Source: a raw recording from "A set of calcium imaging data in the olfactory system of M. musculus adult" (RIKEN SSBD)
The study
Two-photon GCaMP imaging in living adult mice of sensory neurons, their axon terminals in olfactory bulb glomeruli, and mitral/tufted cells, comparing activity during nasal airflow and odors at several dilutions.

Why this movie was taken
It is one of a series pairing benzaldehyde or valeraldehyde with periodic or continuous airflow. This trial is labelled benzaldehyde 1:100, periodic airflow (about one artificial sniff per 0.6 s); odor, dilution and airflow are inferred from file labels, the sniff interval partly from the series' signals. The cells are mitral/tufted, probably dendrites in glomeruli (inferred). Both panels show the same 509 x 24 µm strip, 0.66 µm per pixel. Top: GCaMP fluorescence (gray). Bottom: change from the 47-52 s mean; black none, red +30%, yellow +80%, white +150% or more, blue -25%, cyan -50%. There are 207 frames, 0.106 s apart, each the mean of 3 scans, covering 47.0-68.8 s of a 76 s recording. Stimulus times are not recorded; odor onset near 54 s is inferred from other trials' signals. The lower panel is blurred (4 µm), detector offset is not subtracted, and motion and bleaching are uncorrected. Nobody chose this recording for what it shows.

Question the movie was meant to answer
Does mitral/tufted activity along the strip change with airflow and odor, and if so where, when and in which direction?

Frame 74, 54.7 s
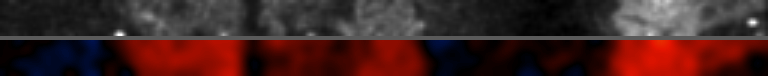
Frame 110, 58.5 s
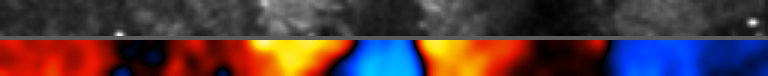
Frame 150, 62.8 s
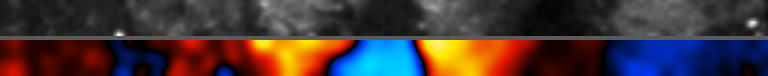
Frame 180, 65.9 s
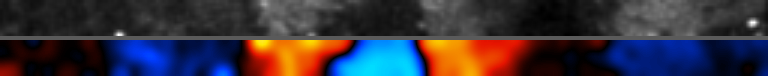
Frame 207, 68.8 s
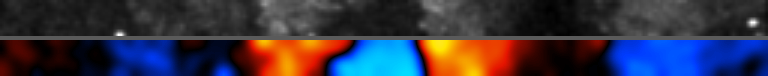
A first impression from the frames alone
One glomerulus bursts to benzaldehyde, falls silent within about 1 s, and then stops answering airflow too. Seen: the middle tufts rise to about 57% above their mean at 55.2 s, cross it at 56.1 s, settle 40-45% below, and lose the 0.6 s rhythm they had before odor. The leading tufts, although suppressed, keep pulsing. Established: strongly stimulated olfactory sensory neurons can fire a short burst and then stop, because sustained depolarization inactivates their sodium channels. Inference: the middle glomerulus may receive the sensory neurons most sensitive to benzaldehyde here. Their depolarization block would explain the early strong burst, the collapse and the loss of airflow drive together, without needing strong bulbar inhibition. Feedforward inhibition remains a good alternative, and a calcium floor could hide small residual pulses.

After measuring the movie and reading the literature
One odor burst, then a glomerulus stays silent
In one imaged field of a living mouse's olfactory bulb, one smell-processing unit answers benzaldehyde with a single burst and fades over one to two seconds in 3 of 3 trials; in both trials with air pulses it then stops following them until the clip ends, while units on either side keep pulsing, and why is not known.

The tests that would settle the cause, imaging sensory axons, a dilution series or blocking inhibition, could not be run. What follows is seen in mitral/tufted calcium only, for one glomerulus in one field.

Before odor, this middle glomerulus brightens with every artificial sniff. At benzaldehyde onset it brightens once, fades with a time constant of 0.7-0.8 s, and stays far below baseline until the clip ends, in 3 of 3 benzaldehyde trials. In the 2 of 2 periodic trials its sniff rhythm falls to 1.6-3% of normal during odor and about 1% afterwards, while the leading tufts in the same frames keep 57% and then 81-85%. A small residue is detectable, so near-silence is the right word. Under continuous airflow the glomerulus loses half its steady level, but airflow rhythm cannot be tested there.

None of 3 valeraldehyde trials shows sustained silence. There the glomerulus reaches a similar peak and pulses with each sniff, then undershoots briefly and, with periodic airflow, keeps pulsing.

Averaging, blur and excerpting do not produce this. About six frames sample each sniff, the measured gray panel has only light smoothing, and 20 of 20 subpatches lose the rhythm in both periodic trials. Clipping is absent and movement small. But the excerpt ends at 68.8 of 76 s, so recovery may be unseen, and odor times are inferred.

The cause is open. Loss of sensory input would remove odor response, airflow response and tonic level together, and lingering excitation of two neighbours suggests the stimulus persists. Three results count against a simple block account. The peak is no higher than the glomerulus's own valeraldehyde peak. A neighbour rises more and is not silenced. And another neighbour loses about three quarters of its airflow rhythm after valeraldehyde although it followed every odor sniff; reduced airflow drive after odor is therefore not peculiar to the silenced glomerulus. Bulbar inhibition is nearly as likely. It would have to be selective and at least 12 s long; uniform inhibition is excluded because other tufts keep pulsing. Block of the mitral/tufted cells themselves is unlikely, since their calcium should stay high.

The nearest opened paper reports burst-then-silence in sensory neurons lacking OMP (PMC7198493). Another reports weaker mitral/tufted responses at high concentration, explained by inhibition (PMC11908152). A paper on peripheral adaptation in glomeruli (PMC6666444) and the likely source paper could not be read. What may remain new is the loss of the airflow-locked signal in one glomerulus after an odor burst.

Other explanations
1. Bulbar inhibition onto these tufts, feedforward within the glomerulus or lateral from benzaldehyde-excited neighbours: about 45%. For: x=262-310 stays excited throughout the silence; x=428-480 reaches 25% of its rise 0.4-0.5 s after the middle patch has half fallen in 3 of 3 trials, so reciprocal interaction is possible; after valeraldehyde the middle patch undershoots and recovers within about 5 s. Against: it must be near-total, selective and last at least 12 s. Strong valeraldehyde activity of x=428-480 does not silence the patch, but inhibition from x=262-310, hardly excited by valeraldehyde, is not excluded.

2. Depolarization block of mitral/tufted cells themselves: about 4%. Dendritic calcium would be expected to stay high; it falls far below baseline.

3. Receptor antagonism or odorant block of transduction channels after brief activation: counted within the nose-level 50%, not separable here.

4. Motion, bleaching, clipping, averaging or indicator floor: about 1%.

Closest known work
Nearest opened:
- PMC7198493 (passages read): sensory neurons lacking OMP fire a burst and fall silent by sustained depolarization, and are also silenced by mechanical puffs. Same proposed mechanism; differs because it is a knockout, recorded outside the animal, and heterozygous cells kept firing.
- PMC11908152 (passages read): mitral/tufted glomeruli in awake mice, benzaldehyde among the odors; nearly half respond less beyond some concentration, especially sensitive ones, explained by bulbar inhibition and stated not to be rapid adaptation. Differs: I saw no burst-then-silence or airflow test in the passages read.

Also opened in part: PMC4585128, habituation after a 30 s odor attributed to sensory neurons; PMC8474650, output adapts while sensory input stays fairly stable, which favors the bulbar rival; PMC6597857, inhalation-linked mitral/tufted suppression.

Not openable: PMC6666444 (Lecoq et al. 2009, "Peripheral adaptation codes for high odor concentration in glomeruli"). By title the closest, but whether it tested airflow drive is unknown to me.

What may be new: one intact glomerulus losing its airflow-locked output for seconds after an odor burst.

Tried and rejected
Display or calcium floor hiding comparable pulses: unlikely, since the patch pulses from equally low brightness after valeraldehyde. Phase cancellation by averaging: rejected, 20 of 20 subpatches in both periodic trials. Tissue movement: under 1 px in 106; about 3 px (2 um) in 104, small against a 33 um patch. Loss of the airflow stimulus: rejected, leading tufts pulse at the same rate. Abrupt stop followed by indicator decay: not supported, because the fade is about three times slower than between sniffs. Peak height as predictor of silencing: fails, x=262-310 rises more and is not silenced. Airflow loss unique to the middle patch: fails, x=428-480 loses most of its rhythm after both odors. Complete absence of rhythm: not supported, a 1-3% residue remains. Searches for the source paper and for a readable in vivo test of depolarization block found none.

